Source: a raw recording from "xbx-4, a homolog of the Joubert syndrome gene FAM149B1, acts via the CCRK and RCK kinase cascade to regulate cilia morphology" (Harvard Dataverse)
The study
The authors film GFP-tagged XBX-4, the worm homolog of the Joubert syndrome protein FAM149B1, in sensory cilia of live wild-type and dyf-18 mutant C. elegans. DYF-18 is the worm CCRK kinase. The archive holds movies, kymographs and particle velocities.

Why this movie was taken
It is one of many raw recordings of amphid, phasmid and AWA cilia made for kymographs. All are deposited, including ones filed as not moving or discarded, so movement should not be assumed. Here a dyf-18 mutant's tail is imaged at the phasmid cilia. Grey is XBX-4::GFP (488 nm), expressed from the xbx-4 promoter (promoter and tag order inferred from the file name); dendrites and tissue autofluorescence may also appear. Single plane, 512 x 512 px, 0.133 µm per pixel; 168 frames, 0.301 s apart, 0 to 50.2 s. No stimulus is recorded; age, immobilisation and orientation are unknown. Light smoothing, fixed contrast with gamma 0.57 (bright spots may clip), no bleach correction. The stack was probably motion-aligned: shifting black borders and whole-image jumps or rotations can be artefacts.

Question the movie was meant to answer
How is XBX-4::GFP distributed in phasmid cilia without normal DYF-18, and do any particles move along them, and if so how fast?

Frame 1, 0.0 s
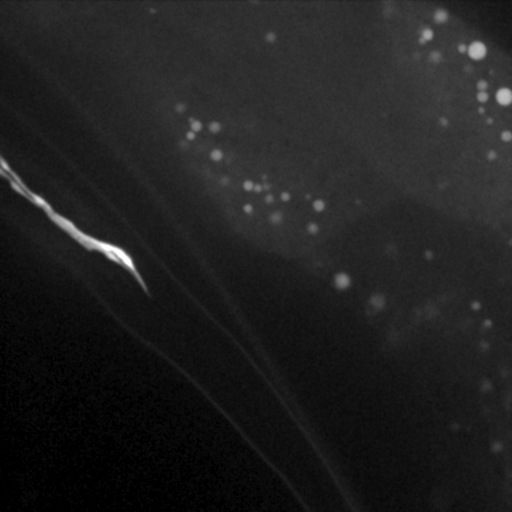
The phasmids are paired sense organs in the worm's tail. On each side, the neurons PHA and PHB send dendrites to an opening in the cuticle, each ending in a cilium, typically several micrometres long. Intraflagellar transport (IFT) builds and maintains these cilia: kinesin-2 motors carry trains and cargo tipward along axonemal microtubules, and dynein-2 returns them. In other work, DYF-18/CCRK activates the kinase DYF-5 to restrain ciliary length, and losing either lengthens cilia [PMC9391949]. The experiment asks where XBX-4 settles, and whether it travels, when DYF-18 function is impaired.

XBX-4::GFP is now concentrated in a bundle of fine strands that narrows to one tip. About 27 µm of it is visible before it leaves the field, too long for normal phasmid cilia, so it probably includes dendrites; the last 5 µm or so, beyond the broad part, may be ciliary. Abnormally long or bunched cilia are another possibility, because no marker shows the ciliary base. XBX-4 therefore reaches this sensory process without normal DYF-18, but one frame cannot show whether it moves or is stalled. Two thin lines on either side of the bundle, closing in beyond its tip, are the cuticle outline of the tail. The round bodies lie outside that outline, behind a separate, ringed cuticle, so they are probably autofluorescent granules of a neighbouring body, either another worm or another bend of this one, and report nothing about ciliary transport.

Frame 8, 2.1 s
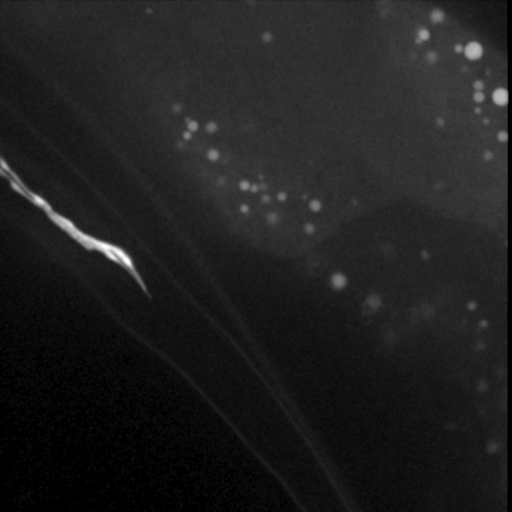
The tail carrying the sensory bundle has slipped against the neighbouring body, probably because a small muscle contraction or slow drift of the worm pushed the two unequally. Between 1.2 and 2.1 s the granules of that body and its ringed cuticle change position relative to the bundle by about 0.35 µm. Judged against the image border, the neighbour stays almost still and the bundle moves, roughly tipward and toward the neighbour. The tail's own cuticle line beside the tip keeps its place with the bundle, so the organ moves with its tail rather than inside it. The granules keep their spacing, so they are not being transported one by one.

XBX-4::GFP keeps the same pattern along the strands. The swelling dims by about 7% during the slip while the tip brightens slightly, which fits a small tilt in focus better than movement of protein. In other work, IFT trains travel at about 0.5 to 1 µm/s and would cover 1 to 2 µm in this time. No bright patch visibly advances that far here, so most of the labelled XBX-4 looks stationary, although dim particles could be hidden in the bright bundle.

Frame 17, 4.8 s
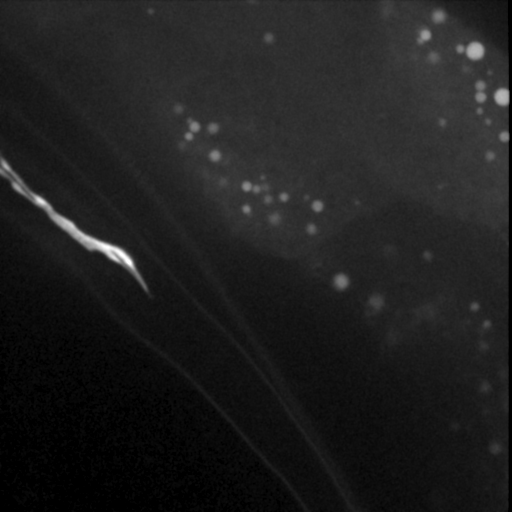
The neighbouring body partly catches up with the tail, undoing some of the earlier slip. From 2.1 to 4.5 s its granules move back relative to the bundle by roughly 0.15 µm, opposite to the first shift. Judged against the image border, the bundle hardly moves and the neighbour follows it in nearly the same direction. Two soft bodies pressed together would do this: the tail's push strains its neighbour, which then creeps after it. By 4.8 s the tail is starting to advance again. The unchanged spacing of the granules argues against their individual transport.

XBX-4::GFP stays in the same strands, swelling and fine tip. At the IFT speeds given earlier, a train would advance about 1.4 to 2.7 µm here, a good part of the tapered end, yet no distinct patch makes such a run. A largely immobile XBX-4 pool remains the simplest reading. Dim moving particles are not excluded, and from this worm alone this cannot be attributed to loss of DYF-18.

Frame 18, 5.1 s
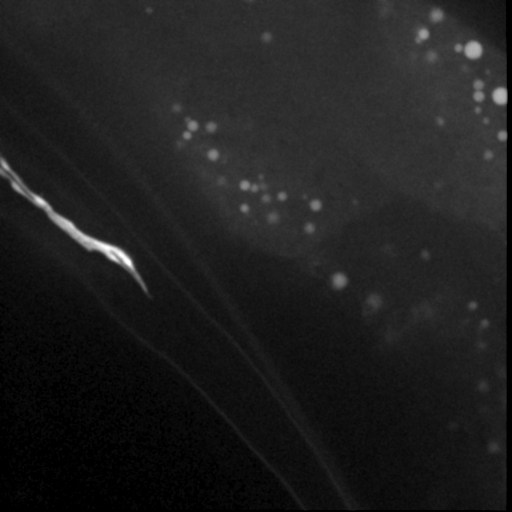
The tail slips abruptly past the neighbouring body, moving the sensory bundle about 0.2 µm within one 0.3 s frame, whereas the preceding catch-up took more than 2 s to cover less. Slow passive drift alone no longer fits well; a small muscle twitch or sudden release of tension is more likely.

The image border shifts with the granules, so the bundle itself moved, roughly tipward and in one piece, and the neighbour followed by only part of that distance.

XBX-4::GFP keeps its pattern along the strands and tip. At IFT speeds a train would cover only 0.15 to 0.3 µm here, too little to judge transport, so this slip is mechanical movement of the tail with its organ, not evidence of XBX-4 transport.

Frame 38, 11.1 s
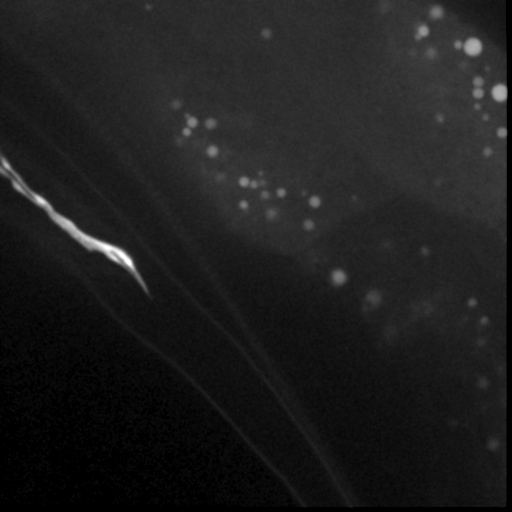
The tail keeps slipping past the neighbouring body, now mostly as a slowing relaxation. The separation grows by about 0.5 µm over 6 s. Roughly a third comes in the first second, another part around 7 to 8 s as the neighbour sinks partway back to its earlier place, then the two rest until 10.8 s. In the last frame the tail speeds up again, by about 0.15 µm. A brief push followed by settling of two soft bodies in contact probably explains the slow phase, and a new slip is beginning.

This is the longest interval so far for judging transport. At the usual IFT speeds, a train would cover 3 to 6 µm, up to the whole tapered end, yet XBX-4::GFP keeps the same swelling, strands and tip, and no moving patch appears in any frame between. That strengthens the case for a largely immobile pool. Trains too dim against the bundle could still be missed.

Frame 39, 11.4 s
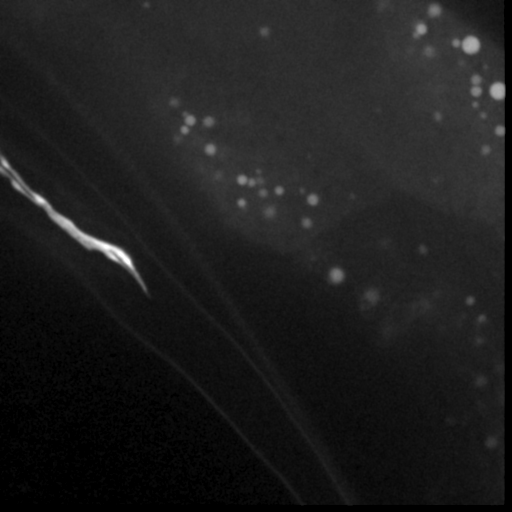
The tail jerks again past the neighbouring body, carrying the sensory bundle a further 0.2 µm or so in one 0.3 s frame, several times the average rate of the preceding 6 s. It continues the speeding-up of the previous frame, so this is one slip spread over more than 0.3 s. A relaxation that is only settling should not speed up like this, so the earlier single twitch followed by settling is incomplete. Repeated small muscle twitches, or stick-slip release of built-up tension between the touching surfaces, fit better. The image border shifts with the granules; the bundle moved tipward and the neighbour stayed still. The fine tip keeps its place in the bundle, so the organ moves as one piece.

XBX-4::GFP keeps its distribution along the strands. A train at IFT speed would cover at most 0.3 µm here, so this frame adds nothing for or against transport.

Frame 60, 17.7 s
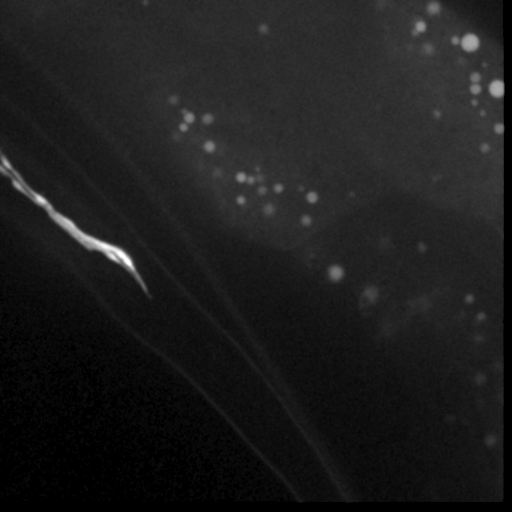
The tail finishes this slip, takes one smaller step and then rests against the neighbouring body. The sensory bundle gains about 0.4 µm tipward, most of it by 12.6 s and about 0.15 µm more between 14.4 and 15.7 s; afterwards it barely moves. The neighbour stays still against the image border. Slips separated by pauses fit intermittent small twitches or stick-slip release better than continuous drift.

The fine tip holds its position within the bundle throughout, so the organ is carried along without stretching, and nothing suggests ciliary growth, which is not expected to be visible within seconds.

XBX-4::GFP keeps its swelling and strand pattern, although an IFT train could have travelled 3 to 6 µm. That again favours a mostly immobile pool, without excluding dim particles.

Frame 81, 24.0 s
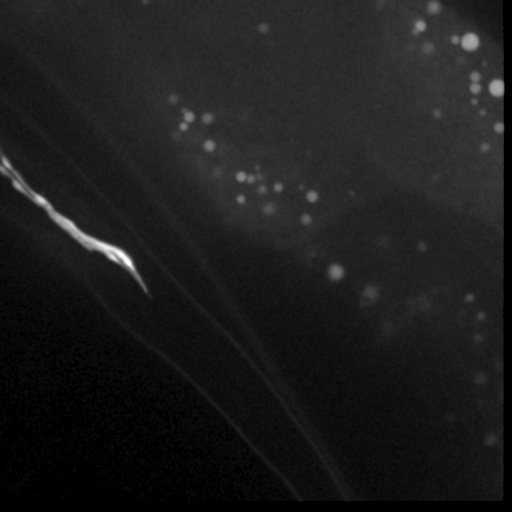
The tail has almost come to rest against the neighbouring body. The sensory bundle creeps tipward by only about 0.15 µm in 6 s, mostly after 20 s, with no abrupt step. Whatever drove the earlier jerks, twitches or stored tension, is largely quiet here. The fine tip neither extends nor withdraws.

With little mechanical motion to confuse the reading, this is the cleanest test of transport so far. An IFT train could travel roughly 3 to 6 µm and should appear at several successive positions along the tapered end. XBX-4::GFP instead keeps its swelling, strands and tip, so most of it is probably held in place or exchanging without net movement. Dim trains could still be hidden, especially where the bright swelling may clip.

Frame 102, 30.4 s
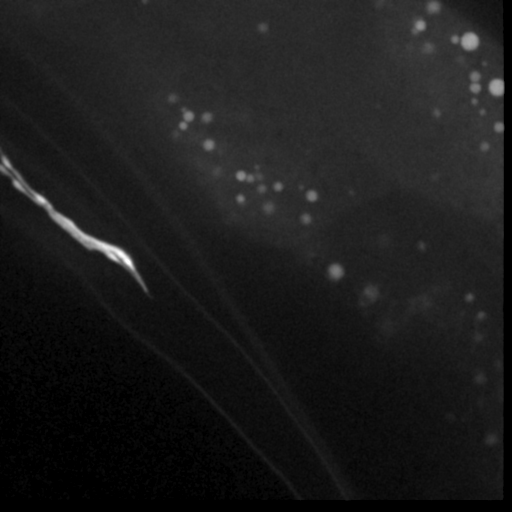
The tail stays mechanically quiet, so the muscle twitches or stored tension behind the earlier slips have not returned. The sensory bundle and the neighbouring body change their relative position by no more than about 0.1 µm, and by less than that over the whole interval.

XBX-4::GFP keeps its swelling, separate strands and tapered tip. Together with the previous rest, this gives nearly 13 s with little movement, long enough for a train at ordinary IFT speeds to cross the whole 5 µm tapered end, even at the slow end of that range. No bright patch makes that passage in any frame. Most of the visible XBX-4 therefore probably belongs to a persistent pool, perhaps bound to membrane or cytoskeleton, although individual molecules could exchange unseen. Faint trains remain possible.

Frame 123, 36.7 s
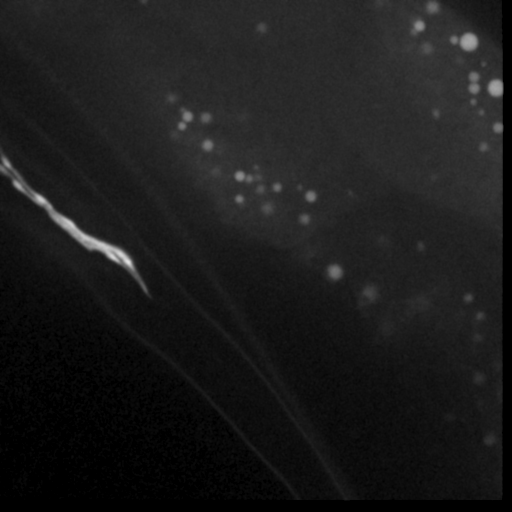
The tail remains almost at rest, but the sensory bundle tilts slowly out of focus. XBX-4::GFP loses about 15% of its brightness in the swelling and the base of the taper, mostly between 33 and 36 s, and these parts broaden, while the dendrite side loses only about 5% and the tip none. Bleaching should dim the whole organ alike, and the granules of the neighbour fade only slightly, so a small roll or tilt of the tail is the likelier cause. Export of XBX-4 from the swelling is possible but would not blur it. The bundle and the neighbour shift by only about 0.1 µm, mostly after 34 s.

The bright patches where strands meet or swell stay put, although a train could have travelled 3 to 6 µm in either direction. They are therefore probably local enlargements or overlaps of the processes, or stalled XBX-4, rather than travelling cargo. In other work, loss of related ciliary kinases can make IFT components pile up at bulged tips [PMC8500422]; here the tip stays dimmer than the swelling and does not bulge, so no clear build-up of XBX-4 is developing. Rapid diffusion balanced in both directions could also leave this pattern unchanged; photobleaching recovery would separate that from binding.

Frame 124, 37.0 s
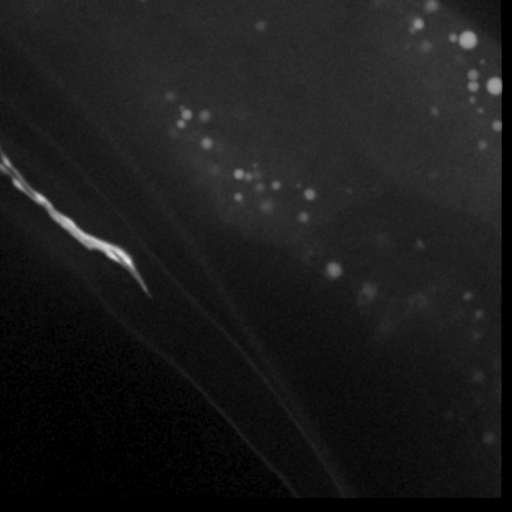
The tail jerks again past the neighbouring body, ending about 20 s of near-rest. The sensory bundle moves roughly tipward by almost 0.2 µm in this single 0.3 s frame, more than it slipped in the whole preceding 6 s, while the neighbour stays still against the image border.

The direction matches the earlier jerks, and the bundle itself has not moved back appreciably between them; the one early partial reversal came from the neighbour following it. A twitching muscle would usually relax back, so repeated one-way steps tilt the balance toward stick-slip release of slowly building tension, though a posture change made in small contractions could look the same.

The fine tip and the bulk of the bundle keep their relation, so the organ moved as one piece. XBX-4::GFP keeps its strands and swelling, but one frame is too short to judge transport.

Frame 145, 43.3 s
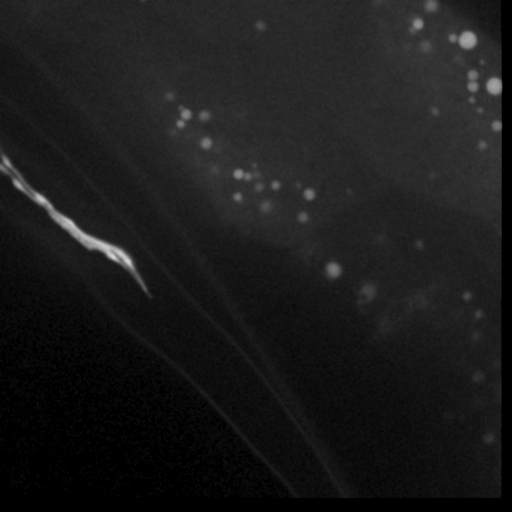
The tail completes its jerk within about half a second and then settles. The sensory bundle slips another 0.15 µm tipward by 37.6 s, rests, and drifts back by about 0.05 µm by 43 s, close to the limit of measurement. So little recoil weakens a simple twitch that relaxes back. It fits stick-slip release better, although a small lasting posture change would also hold its new position.

XBX-4::GFP keeps its pattern, including the narrow dim gap between the strands in the swelling, which persists in place along with the bright patches beside it. The swelling dims a little further. A train could have travelled 3 to 6 µm, yet no patch advances along the tapered end and its tip does not extend. The local bright patches therefore probably follow the shape and overlap of the processes, or a retained XBX-4 pool. Faint trains could still be missed.

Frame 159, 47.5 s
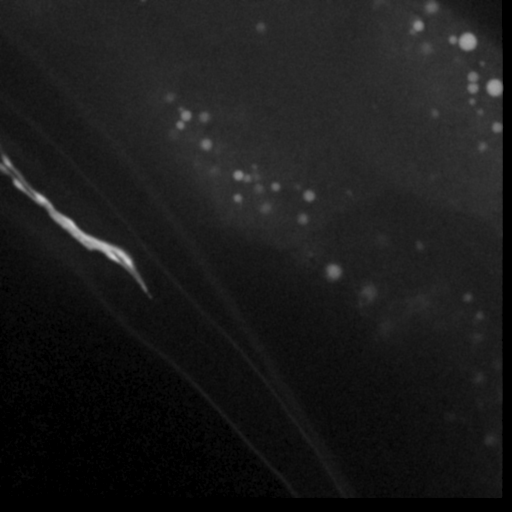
The neighbouring body creeps after the tail again, as it did early in the recording. Its granules shift together by about 0.15 µm, mostly between 44 and 45 s, and then hold. Judged against the image border, the sensory bundle stays where it was, so the tail has not slid back; the neighbour has moved. A delayed yielding of that soft body under the tail's pressure, or a small posture adjustment of its own, would explain this.

XBX-4::GFP keeps its strands, the gap in the swelling and the fine tip. A train could have covered roughly 2 to 4 µm, yet no patch visibly advances or returns, and the pattern does not follow the neighbour's movement. This again suggests a mostly retained pool, with faint trains not excluded.

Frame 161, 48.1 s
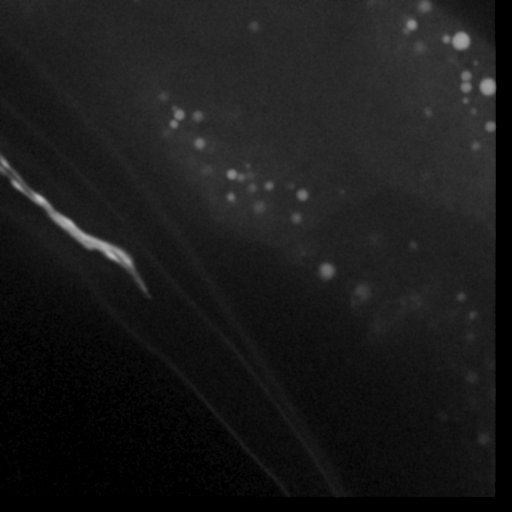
The tail lurches past the neighbouring body in the largest and fastest slip so far, carrying the sensory bundle with it. Their relative position changes by about 0.7 µm in 0.6 s, with roughly 0.15 µm in the first 0.3 s and the rest in the second, as might happen if a contraction builds or a held contact gives way. The image border shifts with the granules, so the bundle moved, roughly tipward, past a nearly still neighbour. Renewed muscle activity and stick-slip release both remain open.

The bundle's strands soften, its brightness dips throughout and the dim gap in the swelling is harder to see, while the granules stay fairly sharp. The bundle probably moved during the exposure or tilted slightly out of focus, rather than its XBX-4::GFP redistributing. A train would cover only 0.3 to 0.6 µm here, so transport cannot be judged.

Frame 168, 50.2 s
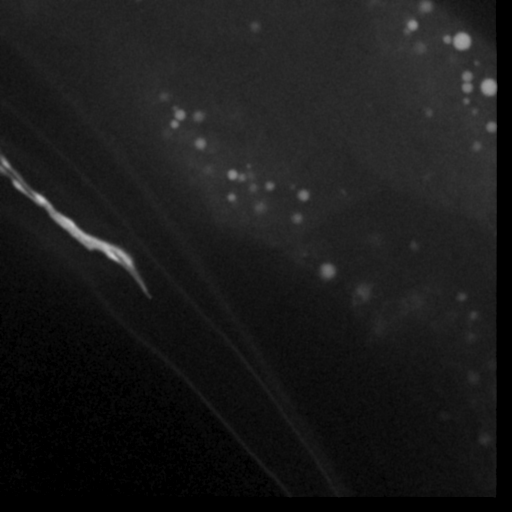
The tail completes its largest slip by 48.5 s and then settles, bent slightly from its earlier shape. Beside the tip, the outer cuticle line still lies as before against the bundle, but farther toward the tail's end both cuticle lines are displaced by about 0.5 µm or more, nearly as much as the neighbouring body. The part holding the organ moved while the end stayed back, so the tail flexed, which makes a muscle contraction likelier for this event than simple sliding. Over the next 2 s the sensory bundle recoils by about 0.1 µm, a small part of the lurch, so the tail keeps its new posture.

The strands and the dim gap sharpen again, but the swelling and the base of the taper stay about a tenth dimmer than before the lurch while the tip looks brighter and the dendrite side recovers. A lasting tilt in focus fits this better than redistribution of XBX-4 within a fraction of a second. A train could have covered 1 to 2 µm, yet no patch advances. Across 50 s, this dyf-18 worm shows XBX-4 entering the sensory processes, but no resolvable particle runs from which to measure a speed. Faint trains remain possible.

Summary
PHA and PHB send dendrites tipped with sensory cilia to an opening in the tail cuticle; in other work, DYF-18 acts through DYF-5 to restrain ciliary length [PMC9391949]. In this dyf-18 mutant, XBX-4::GFP fills a bundle of strands, probably dendrites plus cilia, that swells and then tapers to a fine tip. Its strands, bright patches and tip keep their arrangement from 0 to 50.2 s. Its brightness changes unevenly: the swelling and base of the taper lose about 45%, mostly from 33 s on, and broaden; the dendrite side loses about 15%, as bleaching could explain; the tip brightens somewhat. That pattern probably reports the tail tilting through focus.

What changes is mechanical. Two thin cuticle lines enclose the bundle and mark the tail. The granules and ringed cuticle beside it belong to a neighbouring body, another worm or another bend of this one. The tail, carrying the organ, slips tipward past that body at about 1.5–2, 5, 11–12, 37 and 48 s, the last being largest (about 0.8 µm). The neighbour partly follows at 2–4.5 and around 45 s. Between roughly 17.7 and 36.7 s the tail nearly rests. Muscle contractions or stick-slip release are probable causes; at 48 s the tail visibly bends. These slips carried the organ, not XBX-4 within it.

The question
Partly answered. XBX-4::GFP reaches the phasmid processes without normal DYF-18, is brighter in the swelling and strands than at the fine tip, and forms no clear tip accumulation. No resolvable particle travels along the bundle in any frame, so I can give no speed. In the strands and taper, a test spot 10–15% brighter than its surroundings would have been found, both at IFT-like speed (0.7 µm/s) and, in the taper, at 0.2 µm/s; fainter trains, and any inside the clipped swelling before about 33 s, could be missed. Other recordings of the study show this is not a general rule: another dyf-18 worm has slow tipward tracks in the taper at about 0.2 µm/s, and one wild-type worm has tipward tracks at about 0.7 µm/s, with weaker ones at 0.5–0.7 µm/s in a second. XBX-4 can therefore move with or without normal DYF-18, perhaps more slowly without it, but so few worms cannot establish that. Without a ciliary-base marker, ciliary enrichment remains unresolved.

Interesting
1. The bundle and the neighbouring body end about 2.5 µm apart from their starting alignment, mostly in steps, while the tail's cuticle beside the tip stays with the bundle. The organ is firmly held in its tail, and it is the tail that slides. This is fairly certain; the driving force is not. Imaging muscle calcium, with and without paralysis, would separate contraction from stick-slip.

2. The taper carries no detectable tracks here but does in a sister dyf-18 worm. Transport may be intermittent or vary between worms, or these particles may be too faint. Confidence is low. Longer recordings of more worms, with an IFT marker in a second channel, would show whether trains run without XBX-4.

3. The swelling keeps a narrow dim gap beside fixed bright patches, and wild-type phasmids show a similar gap between two strands that join toward the tip. It is probably the space between the PHA and PHB endings rather than a mutant defect. Transition-zone and membrane markers would locate the swelling; FRAP would distinguish bound XBX-4 from freely exchanging protein.

